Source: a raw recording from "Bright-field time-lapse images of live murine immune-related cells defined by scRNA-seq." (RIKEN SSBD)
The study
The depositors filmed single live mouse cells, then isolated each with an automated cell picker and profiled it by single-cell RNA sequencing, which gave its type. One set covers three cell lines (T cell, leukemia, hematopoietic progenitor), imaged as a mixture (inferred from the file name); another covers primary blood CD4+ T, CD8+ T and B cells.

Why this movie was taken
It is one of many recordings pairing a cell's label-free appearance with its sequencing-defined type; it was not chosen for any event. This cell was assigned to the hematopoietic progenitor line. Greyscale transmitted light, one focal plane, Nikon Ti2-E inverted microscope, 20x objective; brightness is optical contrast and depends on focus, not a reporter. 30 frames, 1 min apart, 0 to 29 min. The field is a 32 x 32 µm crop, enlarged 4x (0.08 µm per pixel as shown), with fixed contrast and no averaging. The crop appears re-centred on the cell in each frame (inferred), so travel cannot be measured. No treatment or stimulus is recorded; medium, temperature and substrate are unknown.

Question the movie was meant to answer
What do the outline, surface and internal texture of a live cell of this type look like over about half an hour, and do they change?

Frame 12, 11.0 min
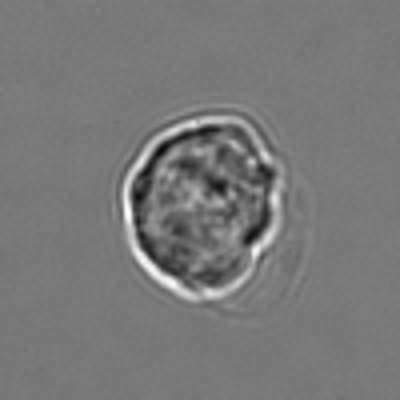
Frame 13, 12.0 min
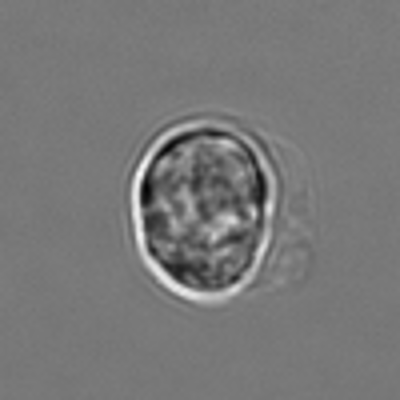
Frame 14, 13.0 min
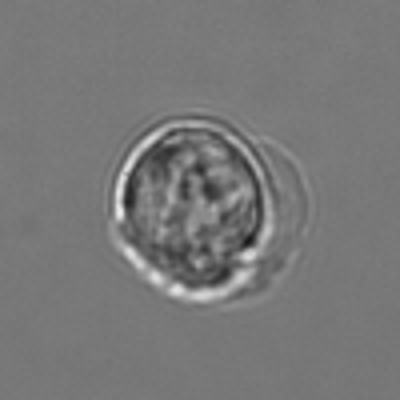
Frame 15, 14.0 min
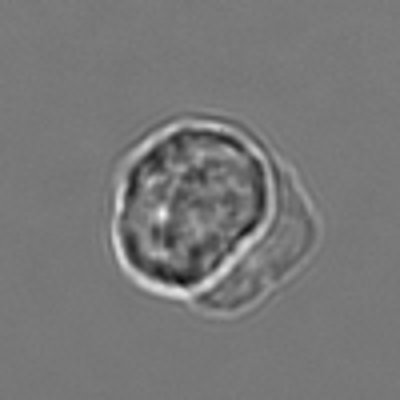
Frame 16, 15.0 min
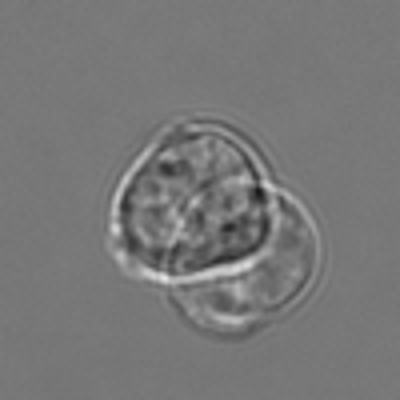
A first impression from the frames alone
Spacing between the cell's two images roughly doubles and changes direction, so it probably records real travel. Seen: the centres look about 3 µm apart, mainly sideways, at 11-13 min (the faint outline is only partly visible, so this is rough). They are about 4 µm apart at 14 min, 5-6 µm at 15-16 min and 6.5-7 µm toward the lower right at 17-19 min. A fixed registration error between tiles should give a constant offset. Inference: the same cell was probably recorded at two moments within each nominal minute, and it sped up or changed heading during 11-19 min. A changing interval between tiles, or a stitcher re-solving its alignment each frame, could mimic this. The artefact may therefore hold a velocity record that re-centring otherwise erased. The notes describe the 16-17 min increase but not the whole trend.

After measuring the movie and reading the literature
Double cell image largely records real travel
For about ten minutes this cell appears twice because it crossed a strip where two photographs, probably taken about 16-20 seconds apart, were blended, and the gap between the copies points the way the cell was moving and mostly grows with its speed.

Untested first: without raw tiles, times or immobile debris, the interval between exposures and the registration error are inferred. This concerns one cell.

The cell does not divide or meet a neighbour between 11 and 20 min; it crosses a place where two photographs were blended. Background noise drops to 0.72 of its usual level and recovers, as averaging two exposures would give. The drop is graded from top to bottom and fits a cross-fade across about 110 µm. So the doubling itself is a product of the depositors' mosaic processing. Re-centring and enlargement would not create it.

The first reader's measurement holds. Spacing grew from 2-3 µm at 12-13 min to 4.4 at 14, about 5 at 15-16, 6 at 17-18 and 7 at 19 min, then 5.7, swinging from sideways toward the lower right. Early and last values rest on partial outlines.

Is it travel? A faint fixed background pattern slides through the crop and reveals the path; mismatched controls passed the same rule 0 of 150 times. Mean speed was about 8 µm/min for eight minutes, 15 from 8 to 15 min, and 21 from 19 to 28 min. Speed could be measured in 6 of 10 doubled frames. In 6 of 6 the offset lies within 22 degrees of the heading, and a constant interval of 0.27 min fits better than a constant offset (1.23 against 1.91 µm rms). Ratios at 14-20 min are 0.26-0.32 min.

Against this: at 12-13 min the ratio is only 0.15-0.21, although speed was already about 15 µm/min, so the early growth is not acceleration. From 15 to 19 min, where the spacing grew further, the pattern gave no usable speed in 4 of 4 steps. The six frames are consecutive views of one cell.

Of 5 other movies, 1 is clearly doubled (plate5_47) and 1 (plate5_63) may begin to be in its last two frames. In plate5_47 the copies are 4 µm apart as the cell moves and coincide at 9 and 29 min when nearly still. Some still frames show a rim about 1 µm out, and an automated all-frame test failed its positive control and settles nothing.

Re-centring did not erase the velocity record; the background keeps most of it. What moved the cell is untested. A round shape and nearly straight path suggest drift or rolling, and stage drift is not excluded.

Doubled moving objects in mosaics are a known problem; MIST (PMC5504007) cites earlier work. What remains is practical: shape and texture from minutes 11-20 here, and doubled frames of plate5_47, mix two moments and should be excluded.

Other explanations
Fixed registration error as sole cause, about 3%: predicts constant offset; fits worse (1.91 against 1.23 µm rms), and plate5_47 copies coincide in some still frames.
Stitcher re-solving alignment each frame, about 8% as main cause: would not predict offsets along the measured heading (6 of 6), but could add about 1 µm and could explain the low 12-13 min values.
Two different cells, about 2%: would not lower background noise by about 1/sqrt2 or cross-fade in complement.
Changing interval between tiles, about 10% as contributor: could explain ratios of 0.15-0.21 at 12-13 min; needs timestamps.
Stage or dish drift instead of cell movement, about 10%: the pattern shift measures cell against sensor or frame. In two plate5 movies one cell moved about 20-29 px/min while the other was mostly slower or still, against common drift, but "plate5" may not mean the same recording. It would still be real displacement between exposures, not cell behaviour.

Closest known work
PMC5504007 (MIST; opened, passages read) is the nearest opened. Same: time-lapse mosaics of overlapping tiles with linear or non-linear blending; its references list "Mosaics of scenes with moving objects" (1998), so the problem is long recognised. Differs: the passages read do not use a doubled object to measure speed. What is left as new: only this instance, with a rough tile interval and the recoverable background track.
PMC4732040 (parallax-robust video stitching; not opened, abstract): ghosting from moving objects in overlaps; surveillance video, ghosts avoided rather than measured.
PMC11520405 (PostFocus; not opened, abstract): immune-cell speeds above 10 µm/min in label-free time-lapse; not about double images.

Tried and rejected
Two-contour fit without arc limits: locked onto the stronger copy or a mixture in several frames.
Coarse band-pass (2-8 px) background correlation: mostly near-zero shifts, contradicting the fine band; attributed to residual structure fixed in the crop, and replaced by a finer band with masking and nulls.
Pattern correlation for 15-19 min: chance-level peaks in 4 of 4 steps, not used.
Specks as registration control: single faint specks at 13, 16 and 18 min, too few and ambiguous.
Plate5_47 fits at 5, 11 and 18 min missed the outer rim, not used as zero offsets; at 3 and 20 min they are approximate.
Automated rim-width test on all 30 plate5_47 frames: no correlation with speed, but it also missed the obvious doubling at 0 min, so uninformative.

